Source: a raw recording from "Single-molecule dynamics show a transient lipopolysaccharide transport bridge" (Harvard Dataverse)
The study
The authors dye-label one subunit at a time (LptA, B, C, D or E) of the machine that carries LPS from the inner to the outer membrane, and film single molecules by TIRF in bacteria (inferred to be live Escherichia coli), under several perturbations with controls.

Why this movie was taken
It is one of many recordings in an arabinose series (labels 0, 1, 5, 15, 30; concentrations unknown) made to compare LptC motion as LptC(G153R), a mutant with disrupted LptA binding, is induced. This is dose label 1; "43min" in the file name may be time since induction, but this is unsure. Single panel, grey: labelled LptC, the inner-membrane-anchored subunit (tag and dye unknown). Cell outlines are not shown; only the coverslip side of cells is lit. 150 frames, 0.10 s apart, 0 to 15.2 s, the start of a 51 s recording; no stimulus during it. Spot-rich 30.7 µm crop, 0.080 µm per pixel, smoothed, background subtracted, fixed contrast with the brightest objects saturated; no bleach or drift correction. Spots can vanish by bleaching, blinking or leaving the lit zone; some may be dye stuck to glass.

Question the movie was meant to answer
How do individual labelled LptC molecules move, if at all, in cells induced for LptC(G153R) at this dose, for comparison with other doses and the uninduced control?

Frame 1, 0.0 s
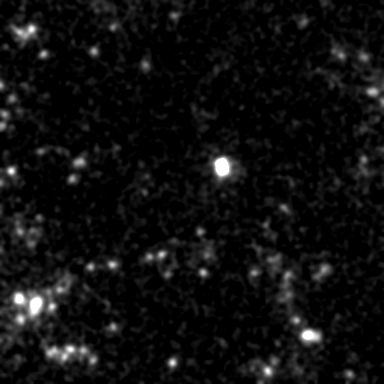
LptC sits in the E. coli inner membrane, held by a single transmembrane helix, with its periplasmic domain passing LPS onward. From other work, the ATPase LptB, with LptF and LptG, extracts LPS from the inner membrane and pushes it through LptC onto LptA. LptA forms a bridge across the periplasm to LptD and LptE, which insert LPS into the outer membrane. A bridged LptC should be tethered to a slow outer-membrane partner, as TolA becomes when a colicin links it to one (PMC5852019), whereas an unbridged one should be freer to diffuse in the inner membrane. The G153R mutation weakens the LptC–LptA joint, so the experiment asks whether inducing it loosens LptC. Whether each dye marks mutant or wild-type LptC is not stated.

At the start, labelled LptC is sparse enough that many molecules or small groups stand apart as compact spots. Several spots line up over about 4 µm near the lower edge, as molecules along one long cell or in a row of shorter neighbours would; no outlines decide between them. The few saturated spots probably hold several dyes, as clusters or as debris on the glass. Fainter haze near some spots could be molecules blurred by movement within the exposure, or out-of-focus fluorescence. One frame cannot separate tethered from diffusing LptC; persistence and displacement will have to.

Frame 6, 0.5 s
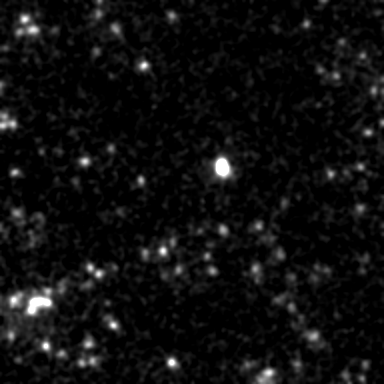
LptC shows two behaviours within half a second: some labelled molecules hold their place, while others rearrange from frame to frame. The line of spots near the lower edge loosens by 0.3 s into a scattered group occupying roughly the same region. This suits molecules wandering within the inner membranes of a few neighbouring cells, with shifts of a few tenths of a micrometre, although crowding and blinking prevent certain linking. The brightest central spot stays fixed, so stage drift does not explain the changes, but its steadiness could equally be glass-bound dye.

Several dimmer isolated spots also stay put while flickering, as tethered LptC would, and so would stuck dye. The bright spot at the lower right drops sharply by 0.1 s and stays dim, probably because dyes went dark or overlapping molecules separated. In the brightest lower-left cluster, a core persists while its neighbours brighten, merge and fade, perhaps crowded LptC moving around it. How many molecules are bridged remains unresolved.

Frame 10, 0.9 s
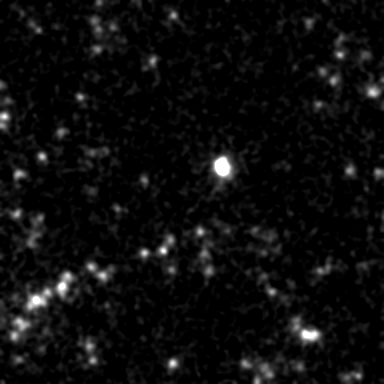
Labelled LptC again splits into confined and mobile molecules, now side by side. Two neighbouring pairs near the lower-left cluster hold their positions to within a few tenths of a micrometre through 0.9 s, as bridged LptC could, though 0.4 s is too short to exclude slow wandering or stuck dye. Nearby, a compact spot smears across roughly a micrometre at 0.6 s and is lost by 0.8 s. That suits a molecule diffusing in the inner membrane fast enough to blur within an exposure, then bleaching or leaving the lit zone.

The saturated lower-left cluster lengthens, then dims and breaks into separate spots by 0.9 s. Its molecules probably spread along a cell while some dyes bleach or blink. Signal at the lower right instead jumps at 0.6 s and stays bright, so molecules must be gathering, entering the lit zone or recovering from dark states. The mobility mixture is clear, but mutant induction cannot yet be credited for it.

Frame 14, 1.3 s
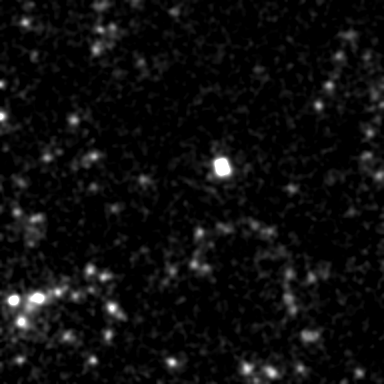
Some labelled LptC, or dye on the glass, stays fixed while other signal roams or turns over. One of the two steady pairs beside the lower-left cluster still holds to within a few tenths of a micrometre, whereas the other fades from 1.1 s and is lost by 1.3 s. Bleaching, blinking or escape from the lit zone would each explain that loss without release from a bridge.

At the cluster's outer edge, a spot appears at 1.0 s, saturates by 1.1 s and then barely moves. It could be LptC captured at a bridge, but dyes recovering from dark states or material settling on the glass fit as well.

Above the cluster, haze persists over roughly 1.4 by 3 µm while its internal texture shifts, probably mobile LptC blurred within one cell's inner membrane. The lower-right signal dims, recovers and dims again, so its earlier rise was not a lasting accumulation.

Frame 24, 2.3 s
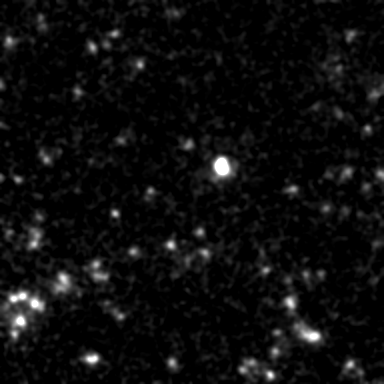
LptC keeps its mixed mobility, and longer viewing separates slow wanderers from steadier signal. One isolated spot beyond the inner end of the lower-left chain appears at 1.5 s and roams about 0.7 µm by 2.3 s, probably LptC drifting slowly in the inner membrane. Some 3.5 µm away, and so in another cell, a second spot (if one molecule) ranges over about 0.7 µm until 1.8 s, then stays within about 0.2 µm from 2.0 to 2.3 s. This could be tethering to LptA, but so few samples cannot exclude chance.

The chain's labelled LptC brightens mid-way at 2.0–2.1 s, then spreads and dims, a transient overlap rather than lasting assembly. Its lower spot holds within about 0.2 µm for nearly the whole second, as bridged LptC or stuck dye would.

The edge spot I called nearly fixed elongates and shifts about 0.5 µm by 1.8 s, weakening capture or glass adhesion as explanations. The surviving steady pair also breaks up after 1.8 s, through movement or dye loss.

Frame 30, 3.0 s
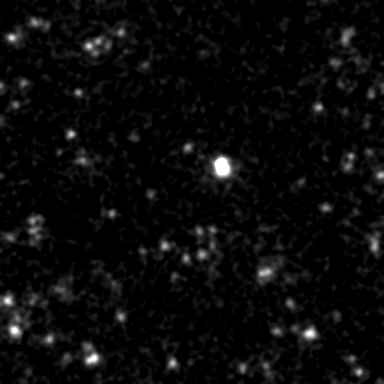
LptC keeps its mix of confined and wandering molecules, and the confined behaviour now has longer support. Between the lower-left cluster and the lower edge, one isolated spot stays within about 0.2 µm from 2.3 to 3.0 s, flickering at 2.8 s. This is consistent with LptC tethered through LptA, but also with stuck dye.

Just beyond the cluster, diffuse signal sharpens into a bright spot at 2.7 s, barely shifts through 2.9 s, then leaves only haze at 3.0 s. LptC may have paused and then moved away or darkened; bleaching alone would not prove release from a bridge. The cluster itself loses its arc of spots and dims. Its spread of roughly 2.5 µm in both directions is wider than a typical E. coli cell, so it probably includes several cells.

Below it, two spots about 0.7 µm apart each hold within roughly 0.1 µm from 2.6 to 2.9 s, and by 3.0 s only the inner one is left. These are two confined molecules or groups side by side, one of which then goes dark or moves, rather than one assembly that splits and re-forms.

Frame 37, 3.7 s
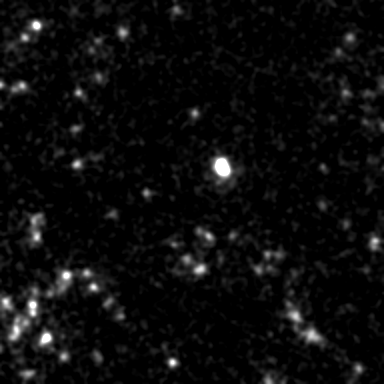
Beside the lower-left cluster, labelled LptC goes from blurred to briefly confined. A faint arc of haze at 3.1 s, probably fast-moving or out-of-focus LptC in one or more inner membranes, sharpens into separate spots by 3.3 s. Two at its crest then hold within about 0.1–0.2 µm from 3.5 to 3.7 s. Capture by LptA bridges could do this, but the arc brightens along much of its length, so those cells may instead have moved deeper into the lit zone. The reappearing signal means the arc's loss by 3.0 s need not have been bleaching.

At the arc's inner end, one spot stays within about 0.1 µm throughout, tethered LptC or stuck dye. Below the cluster, another saturates by 3.2 s and then barely moves, while its bright neighbour vanishes after 3.1 s.

At the lower right, signal spreads into a streak of about 4 µm, as LptC dispersing along a cell would, and the mid-field group reshuffles. Mobility remains mixed.

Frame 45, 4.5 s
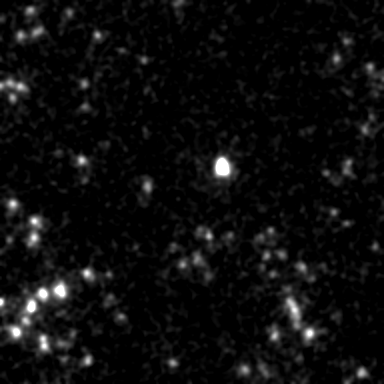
Along the lower-left arc, much of the labelled LptC passes from blurred signal to compact, steady spots. By 4.1–4.5 s it forms a beaded chain about 7 µm long, longer than a typical E. coli cell, so probably more than one cell. Two mid-chain spots hold within about 0.2 µm, one from 4.0 s and the other from 4.2 s. A crest spot does the same from 3.7 s while its outer neighbour shifts about 0.7 µm and is lost by 4.4 s. Such neighbours suit bridged and unbridged LptC, but fixed dye or crowding could also give steady spots.

The bright spot below the cluster moves about 0.5 µm by 4.1 s, then dims and splits by 4.4 s, so my earlier "barely moves" held only briefly; it is probably several molecules. Above the cluster, a pair blurs at 4.0 s and sharpens again in place by 4.4 s, showing that dimming alone does not mean release. At the lower right, the streak breaks up and partly re-forms, as mobile LptC would.

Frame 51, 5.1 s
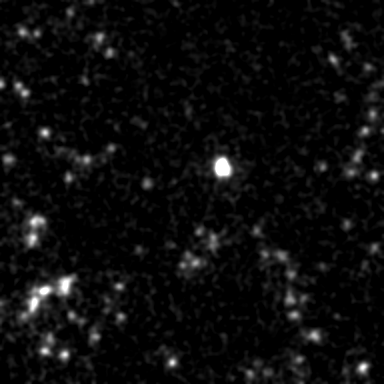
Within the lower-left arc, some labelled LptC stays confined while signal around it turns over. Three beads hold within roughly 0.2 µm until 4.8 s; the middle one dims at 4.9 s and is bright again in place at 5.0 s. This suits tethered molecules with a blinking dye, or fixed dye. Beads at both ends fade or smear out by 4.8 s, so the 7 µm chain was only brief. At 5.1 s the inner bead gives way to a bright, elongated patch displaced about 0.6 µm, so it was not permanently anchored, unless new molecules arrived there.

To the side of the arc, a dim spot stays within about 0.1 µm throughout, as bridged LptC or stuck dye would. Below it, the bright spot recompacts, saturates at 4.7 s, then dims and creeps about 0.7 µm, probably slow LptC. Lower-right signal breaks into a shifting string of spots, again favouring mobile molecules.

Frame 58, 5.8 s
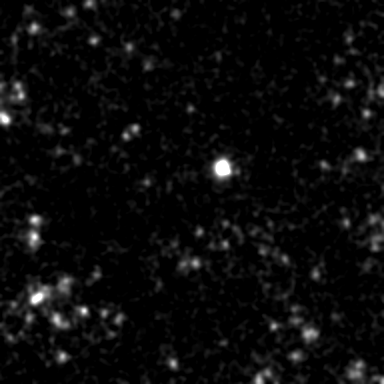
LptC keeps its mixed mobility, and several confined spots now last longer. Beside the arc, a dim spot stays within about 0.2 µm throughout, and a mid-field pair about 1 µm apart holds similarly from 5.2 s while the signal around it turns over. Bridged LptC would behave this way, but so would stuck dye. Below the arc, a bright spot is lost around 5.3–5.5 s and returns in place from 5.6 s, suggesting a dark dye rather than release; its neighbour disappears.

The arc's inner patch changes shape but stays in place until 5.7 s, then collapses to haze by 5.8 s while the outer bead brightens. Local defocus alone would not explain these opposite changes, and transfer across the 2.4 µm gap in 0.1 s is too fast for ordinary inner-membrane diffusion. Separate dispersal, overlap or blinking is likelier.

At the lower right, the string dissolves except for one flickering end spot. Unbridged LptC could be dispersing around a more confined group.

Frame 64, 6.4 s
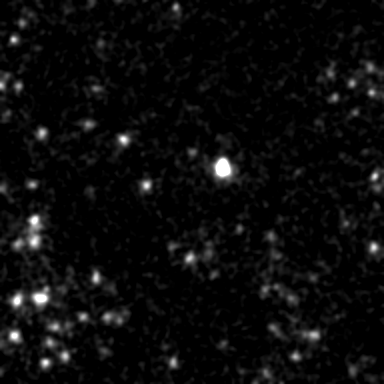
Labelled LptC stays mixed, and some apparent confinement now ends. The mid-field pair breaks into blurred signal from 5.9 s; a single compact spot lies between the two former positions by 6.3 s. This suits molecules moving and overlapping, weakening permanent bridging or stuck dye for that pair. Below the arc, another spot holds until 6.1 s, then shifts about 0.5 µm by 6.3 s. LptC may have come loose from LptA, but a whole slow-moving complex or chance diffusion fits too.

Above the arc, two bright spots persist: the upper stays within about 0.1 µm while the lower drifts about 0.3 µm, so they are not one rigid assembly. The arc's outer bead also persists, whereas its inner haze fades by 6.4 s. Beside them, a dim spot brightens at 6.0–6.2 s and dims again nearly in place, probably through dye flicker, depth changes or overlap rather than LptC binding or release.

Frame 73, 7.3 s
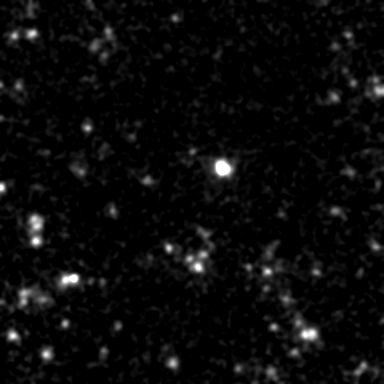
Labelled LptC along the lower-left arc switches between compact and spread states without resolving into one behaviour. The bead at its inner end brightens at 6.5 s and stays within about 0.3 µm until 6.7 s, then is lost by 6.9 s. The outer beads persist until 7.1 s but give way to haze by 7.3 s. Meanwhile a bright pair replaces mid-arc haze about 2.7 µm away. Crossing that distance in 0.2 s would be too fast for typical inner-membrane diffusion, so mobile LptC probably overlapped or slowed locally as the outer group dispersed or went dark.

Above the arc, the lower bright spot now holds within about 0.2 µm. The upper one lengthens because a second spot joins it from 6.7 s about 0.5 µm away, while its own peak is still found within about 0.1 µm of its earlier site, merging with the newcomer at 7.1 s. Both sites therefore keep LptC, or stuck dye, through the second, with mobile or newly lit molecules arriving beside one of them. A mid-field spot stays within about 0.1 µm from 6.7 s beside shifting neighbours, as bridged LptC or stuck dye would. At the lower right, the end spot persists while surrounding signal reshuffles, then brightens as a close pair, supporting a confined group among mobile molecules.

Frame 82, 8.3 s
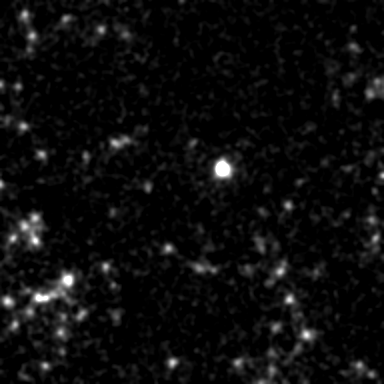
Labelled LptC in the lower-left arc spreads out and then gathers again, with one confined molecule or group beside it. By 7.5 s the bright mid-arc pair dims to haze in place while a bright spot appears about 1.8 µm away, too far for ordinary inner-membrane diffusion in 0.1–0.2 s, so these are probably different molecules. At 7.7 s signal fills a streak about 3.4 µm long, as LptC spread along one cell or two cells end to end would; by 7.8 s it is beaded. One bead forms near the pair's old site at 7.8 s and stays within about 0.2 µm to 8.3 s, saturated in most of these frames. Repeated brightening there could reflect recapture at bridges, but crowding, return within a small cell, or membrane closest to the glass fits too.

Above the arc, the lower spot stays within about 0.1 µm all second while its upper neighbours rearrange, strengthening the case for tethering or stuck dye. Likewise, the mid-field group fades to a faint streak, but its outer spot stays put, so defocus of the whole field is unlikely.

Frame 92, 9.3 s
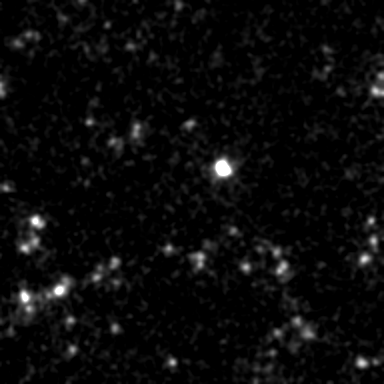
LptC stays mixed, but one spot with long apparent confinement now changes. Above the arc, the lower spot stays within about 0.2 µm until 9.1 s. By 9.3 s only a dim spot remains there, with a brighter one about 0.9 µm away. One tethered molecule may have come loose while another stayed, but arrival of a separate molecule fits too, so this weakens only the idea of a single stuck dye. Its upper neighbour becomes compact and holds from 9.0 s.

Within the arc, the saturated bead resolves into two spots about 1.1 µm apart at 8.4–8.5 s. By 8.6 s one saturated peak stands close to the outer of the two, so the apparent jump is probably one group fading or merging while the other brightens, not one body moving. That peak stays within about 0.3 µm, elongates at 9.0 s and splits again at 9.1 s. The bead thus contains at least two labelled LptC molecules or groups that overlap and separate, not one fixed assembly.

Beside the arc, two dimmer spots creep about 0.4–0.9 µm, as slow LptC or moving complexes might. The mid-field outer spot stays within about 0.1 µm, arguing against stage drift.

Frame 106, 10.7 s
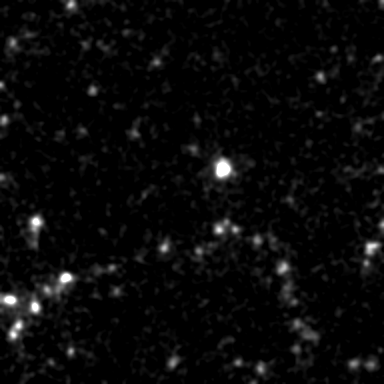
Labelled LptC in the lower-left arc spreads into a continuous string, gathers, then settles into a few separate foci. The two bright groups at 9.3 s give way by 9.8 s to beads over about 8 µm, probably in more than one cell. Three saturated spots crowd the middle at 10.0 s, then thin out. By 10.5–10.7 s an outer spot and an inner bead each hold within about 0.2 µm, while a nearby lower spot shifts about 0.5 µm. Bridge capture beside freer LptC would fit, but overlap, blinking and a 0.2 s hold leave this open.

Above the arc, the upper spot stays within about 0.1 µm throughout, extending its hold to roughly 1.7 s. The lower signal fades by 9.8 s and returns only faintly, so confinement is molecule-specific, or one is glass-bound dye.

At mid-field, a bright pair appears between 10.5 and 10.7 s, probably through entry into the lit zone, dye recovery or slowing. The isolated neighbour, fixed within about 0.1 µm for nearly 4 s, begins to move at 10.5 s and lies about 0.3 µm away by 10.7 s. Loss of an LptA tether would look like this, as would one dye going dark while a mobile LptC takes its place; permanently stuck dye would not move.

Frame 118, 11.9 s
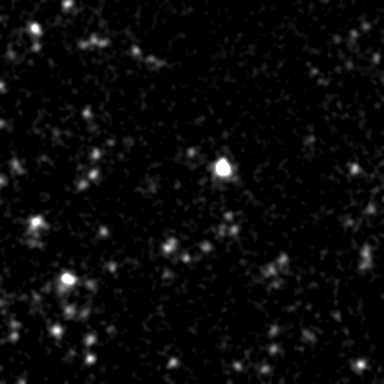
A mid-field LptC spot breaks a long hold and settles again almost where it was, while signal in the arc's inner bead spreads and regathers. The mid-field spot strays about 0.5 µm from its former site by 10.9 s, returns by 11.3 s, and then holds within about 0.1 µm, a little over 0.1 µm from where it began. LptC that lost its LptA tether and was recaptured nearby would do this. A second, mobile molecule appearing as the first went dark fits too, but dye fixed to the glass could not itself make the excursion.

In the arc, the bead's brightest point shifts about 1.2 µm along it by 11.1 s, works back from 11.2 s, and is saturated within about 0.2 µm of its old site from 11.5 s. Signal also forms a beaded string about 6 µm long at 11.5 s, then thins. LptC roaming the length of one small cell would return this way; recapture by bridges, new molecules or membrane nearest the glass remain possible.

Beyond the bead, a dim spot stays within about 0.1 µm throughout, as does the upper spot above the arc, now held for roughly 2.9 s. Both suit bridged LptC or stuck dye. In the newer mid-field pair, one member also holds while the other shifts and dims, again pointing to molecule-specific confinement.

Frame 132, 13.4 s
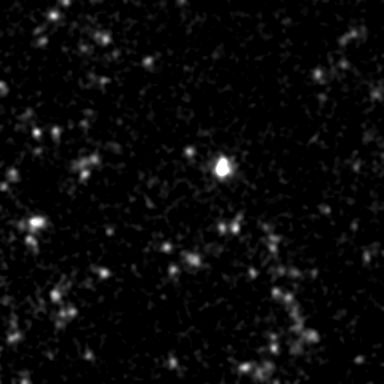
One confined LptC molecule beside the arc's inner bead comes loose while others stay put. This dim spot keeps within about 0.1 µm until 12.5 s, then moves steadily about 0.8 µm by 13.3 s without vanishing. Stuck dye cannot do this. LptC released from LptA and drifting slowly, perhaps still with LptB, F and G, would; so would a whole complex or a cell end that shifts.

The inner bead loses LptC over the same period. It keeps its peak within about 0.3 µm but dims after 12.5 s and spreads to haze by 13.2 s; at 13.4 s the nearest bright spot lies about 1.6 µm from the former peak. Dispersal of several molecules, with some bleaching, fits better than one bridged complex. The new spot may be a different molecule.

Above the arc, the upper spot remains within about 0.15 µm, extending its hold to roughly 4.4 s. Its companion signal shifts from below to beside it and below again, as mobile LptC confined to one cell might. The mid-field spot stays within about 0.1 µm. At the lower right, scattered signal becomes a beaded string of over 4 µm by 13.4 s. LptC probably spread along a cell there, or membrane moved deeper into the lit zone.

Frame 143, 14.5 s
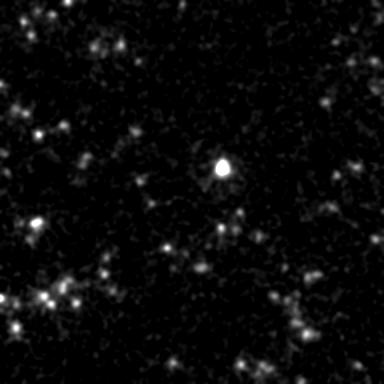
Labelled LptC along the lower-left arc spreads into faint signal, then reappears as many compact spots. By 13.8 s most of the arc is haze, but from 14.0 s it sharpens into beads spanning several micrometres. Two beads persist to 14.5 s within about 0.3–0.4 µm, while others shift or disappear. Slowing or bridge capture could do this, but so could dye recovery or membrane settling closer to the glass. Beyond the arc's outer end, a spot saturates at 13.8 s and lengthens into a streak by 14.3 s, probably several molecules.

Above the arc, the upper spot holds within about 0.15 µm, now for roughly 5.5 s. Its lower and side companions are both visible at 13.9 and 14.3 s, brightening and dimming nearly in place, so my earlier reading of one mobile companion was probably wrong.

The steady mid-field spot dims at 14.1 s and recovers in place, as a blinking dye would, while its neighbours rearrange. Confinement remains molecule-specific, though glass-bound dye is still possible for some spots.

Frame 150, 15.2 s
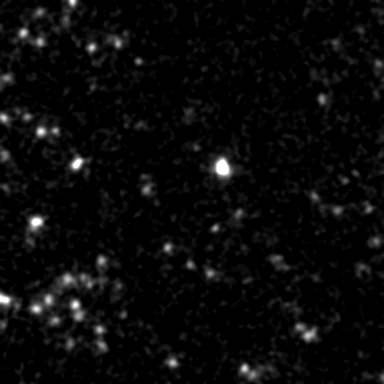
Labelled LptC in the lower-left arc spreads from two bright groups into many separate spots, while neighbours stay confined. One group saturates at 14.6 s and breaks up by 14.7 s. By 15.2 s, separate spots also lie below the arc, as mobile LptC spreading through several cells would, though dye recovery could add some. A lower bead flickers but keeps within about 0.4 µm, consistent with bridging or local crowding.

Above the arc, the upper spot holds within about 0.15 µm, now for roughly 6.2 s: tethered LptC or stuck dye. Farther above, two spots close steadily from about 2.2 to 1.2 µm apart, mostly because one moves. Slow diffusion can produce such a run by chance. At the lower right, the string fades, but its end spot dims and recovers nearly in place, resembling a confined group with flickering dyes.

The recording thus still shows mixed mobility; attributing it to LptC(G153R) requires the other doses and uninduced control.

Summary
LptC sits in the inner membrane and passes LPS to LptA, which bridges the periplasm to LptD and LptE. A bridged LptC should be nearly immobile, whereas an unbridged one should be freer to diffuse. Throughout the 15.2 s, labelled LptC showed both behaviours, and at least two spots appeared to switch between them.

Pooled over time, the signal outlines short rods, so the lower-left arc is a row of at least five cells. It alternated between haze or streaks (3.1, 7.7, 13.8 s) and beads (4.1–4.5, 7.8, 14.0–15.2 s). At the lower right, molecules spread into strings around a persistent, flickering focus.

Other signals stayed confined. Above the arc, haze became two compact foci by about 4.5 s, and the upper held mostly within 0.15 µm from 9.0 to 15.2 s. A mid-field spot held within 0.1 µm at 6.6–10.4 s, strayed 0.5 µm, then held again from 11.3 s. An isolated spot near the lower edge, outside any rod, stayed within 0.15 µm in every frame. It and the saturated central spot are probably glass-bound; they rule out large drift. Overall signal fell by about 30%, so bleaching did not empty the field.

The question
Partly. At this dose LptC is heterogeneous: some molecules redistribute within tenths of a second, some creep 0.4–0.9 µm over one to two seconds, and some stay within 0.1–0.2 µm for seconds. Fractions cannot be read by eye, because crowding and blinking break tracks and some steady spots may be stuck dye.

No loosening by dose is visible either. The correlation of local signal with itself halves between lags of 0.1 and 0.5 s here. The fraction left is 0.48 here, 0.34 and 0.47 in two other recordings at this dose, 0.42 and 0.47 uninduced, and 0.52 at dose 30. Replicates differ as much as doses, and blinking also feeds this measure, so a modest effect could be hidden. The labelled allele is not stated.

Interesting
1. Confinement can end and resume. Besides the mid-field spot, one beside the inner bead held within 0.1 µm from 10.5 to 12.5 s, then moved 0.8 µm by 13.3 s. That is farther than the 0.18 µm confinement radius of the outer-membrane protein FepA (PMC5147803), so it could be LptC leaving LptA but keeping LptB, F and G. The moves are fairly secure, the cause is not: molecules may have swapped, or a cell shifted. TonB, an inner-membrane protein, is also confined (0.27 µm radius, same source), so confinement alone does not prove a bridge. Two-colour tracking of LptC with LptA or LptB would test it.

2. Neighbouring arc cells sharpen together (3.1–3.7, 13.8–14.1 s). Signal in four of the five cells rises and falls partly in step (correlations 0.2–0.4), while the rest of the field does not follow. Individual captures should not be synchronous, so movement of the cell row within the lit zone is likelier, with moderate confidence. A membrane marker filmed simultaneously would test it.

3. LptC signal keeps returning near the inner bead (7.8, 10.7, 11.5–11.9 s). Pooled signal is nearly even along about 1.4 µm there, so return within one small cell explains this more simply than a fixed cluster of bridges. Dwell maps with labelled LptD would separate these.

